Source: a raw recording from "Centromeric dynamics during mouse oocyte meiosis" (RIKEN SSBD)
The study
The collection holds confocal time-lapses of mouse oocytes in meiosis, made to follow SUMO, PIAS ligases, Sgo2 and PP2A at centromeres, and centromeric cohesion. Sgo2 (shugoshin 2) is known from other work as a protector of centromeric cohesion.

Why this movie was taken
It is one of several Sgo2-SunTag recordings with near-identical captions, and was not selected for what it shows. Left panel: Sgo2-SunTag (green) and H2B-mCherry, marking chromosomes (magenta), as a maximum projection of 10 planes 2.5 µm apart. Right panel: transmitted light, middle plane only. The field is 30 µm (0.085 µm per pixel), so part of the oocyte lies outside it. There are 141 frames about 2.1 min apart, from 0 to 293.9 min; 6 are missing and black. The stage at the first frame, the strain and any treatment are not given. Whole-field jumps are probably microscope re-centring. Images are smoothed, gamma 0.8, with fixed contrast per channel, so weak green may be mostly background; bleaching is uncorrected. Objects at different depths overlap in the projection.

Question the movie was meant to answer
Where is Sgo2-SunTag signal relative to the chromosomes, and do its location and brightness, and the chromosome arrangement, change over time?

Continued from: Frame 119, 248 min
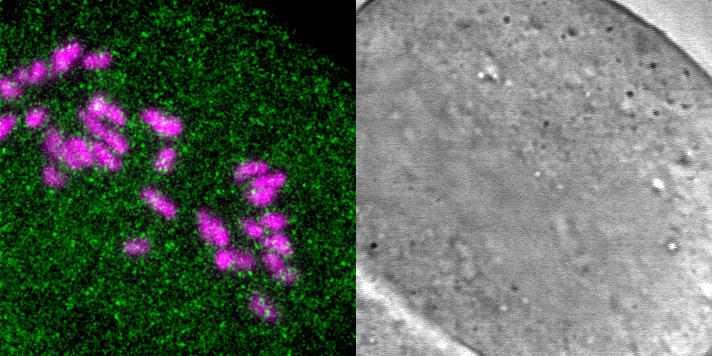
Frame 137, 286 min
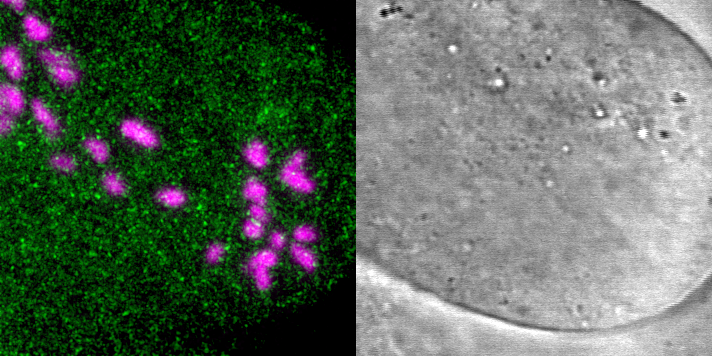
The oocyte keeps its chromosomes condensed in a meiosis II-like state, still with neither a metaphase plate nor a second anaphase. Rods regroup repeatedly along the array, bridging its middle at 260-267 min. By 273-286 min only a few bodies lie between two loose groups. This gap resembles the one that closed earlier, and bodies do not split together, so it is not segregation. The group toward the rounded end forms a loose column about 12 µm long by 286 min, oblique to the array rather than an ordered plate. Unstable microtubule attachments probably drive this shuffling, while turning of the cell changes the view.

One chromosome in that group carries a very bright Sgo2-SunTag spot at 254 min, not seen at 260 min. It may be a centromere or an overlying aggregate. Weaker specks at 279-286 min show no sustained reloading. A diffuse Sgo2-SunTag patch, faint from 267 min and clearer later, lies in cytoplasm beside the group; reporter accumulation or autofluorescence could explain it.

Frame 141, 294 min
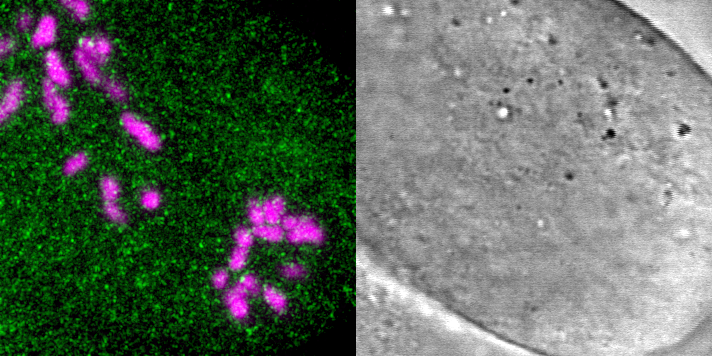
The oocyte ends the recording with condensed chromosomes in a meiosis II-like state, still without a metaphase plate or second anaphase. The group toward the rounded end keeps regrouping: its column breaks into clumps at 290-292 min, and by 294 min several bodies crowd at its inner end, leaving an open arc about 10 µm long. Unstable microtubule attachments probably drive this. The gap to the other group widens by only 1-3 µm as one body between them shifts away, and no sisters split together, so this is not poleward segregation. The cortex turns with the array, so rotation of the cell explains its steeper slant.

Sgo2-SunTag marks a few contacts between bodies: within the column at 286 min, in the lowest clump at 290 min, and again in that clump at 294 min. Some centromeric Sgo2 may therefore remain, weakening "undetected", but no site stays continuously visible and sustained reloading is unproven. The diffuse cytoplasmic patch spreads and fades.

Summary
Sgo2 is known to protect centromeric cohesin, so that homologues separate at anaphase I while sisters stay joined. At 0-25 min this mouse oocyte holds about 20 condensed, probably bivalent chromosomes in a steady formation about 17 µm across, most likely a metaphase I plate viewed along the spindle axis. Between 27 and 34 min they resolve into smaller, partly two-lobed bodies, consistent with separase cleaving arm cohesin. The cortex contracts from 34 min. As the array turns into view, the rods lie along one axis and part into two groups by 48 min while a large lobe forms, so anaphase I is likely. The set still in view packs into a telophase-like mass by about 65-71 min and loosens from about 115 min into compact rods. It never visibly decondenses, which fits direct entry into meiosis II. Sgo2-SunTag spots fade during anaphase and return from about 115-122 min, before the rods disperse. By 168 min the rods are strung over 25-27 µm, and they shuffle there until 294 min without a metaphase II plate or synchronous second separation. Microtubule attachments are probably unstable, but the spindle is unlabelled. Cell rolling explains some of the reorientation.

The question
Sgo2-SunTag forms small spots at chromosome tips, edges and contacts, probably centromeres, most convincingly on the central chromosome at 15-23 min. Its brightness changes with the cycle. Spots fade from about 29 min, and from 40 to about 110 min they are no brighter than cytoplasmic specks. Crowding does not explain this, because rods at 40-46 min are well separated and still bare. Spots return from 115-122 min at about their earlier brightness while the set is still packed, which favours renewed recruitment over mere exposure of hidden sites. Two other oocytes of the collection lose and regain spots over a similar 75-90 min, a third loses them at anaphase I, and such loss and return is reported for Sgo2 in mouse oocytes (PMC12436617). The spots sit at rod ends, inward faces and junctions at 139-168 min, then become sparse and intermittent to 294 min. Cytoplasmic signal stays level meanwhile, so bleaching is a poor explanation. Single-spot flicker is unreliable because of coarse depth sampling, and no centromere marker is present. Chromosome arrangement: probable end-on plate (0), resolved (31-34), packed (65), dispersed (149), strung out (294 min).

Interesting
1. Sgo2-SunTag is undetectable on chromosomes for about 80 min between the divisions. If endogenous Sgo2 behaves alike, pericentromeric cohesin is poorly protected then, so separase probably has to be inhibited again before it can cut what remains (as argued in PMC12436617). Confidence is fairly high for the loss and return of signal, moderate for the protein itself, because weak residual binding would be missed. Staining endogenous Sgo2 with a kinetochore marker, alongside a separase sensor, would test this.

2. The lobe reaches at least 25-29 µm, large for a polar body. Division may be unusually equal, or the lobe may be the oocyte itself. In other mouse oocytes, polar bodies come out too large when the spindle moves after anaphase onset but fails to make the cortex protrude (PMC6168559). Confidence is low to moderate, because the field misses much of the cell. Whole-oocyte imaging with membrane and spindle labels would decide.

3. Chromosomes stay condensed but form no metaphase II plate by 294 min, about 4.4 h after separation began. Oocytes usually take about 4 h from polar-body extrusion to metaphase II (PMC12436617), so this may be slow alignment, and another oocyte of the collection also lacks a plate at the end. The roughly 30 bodies at 187 min fit 20 dyads with splayed chromatids, though early sister separation is not excluded. Failure to align in view is fairly certain; its cause, including imaging stress, is not known. Longer recording with labelled tubulin and kinetochore counts in full-depth stacks would test this.

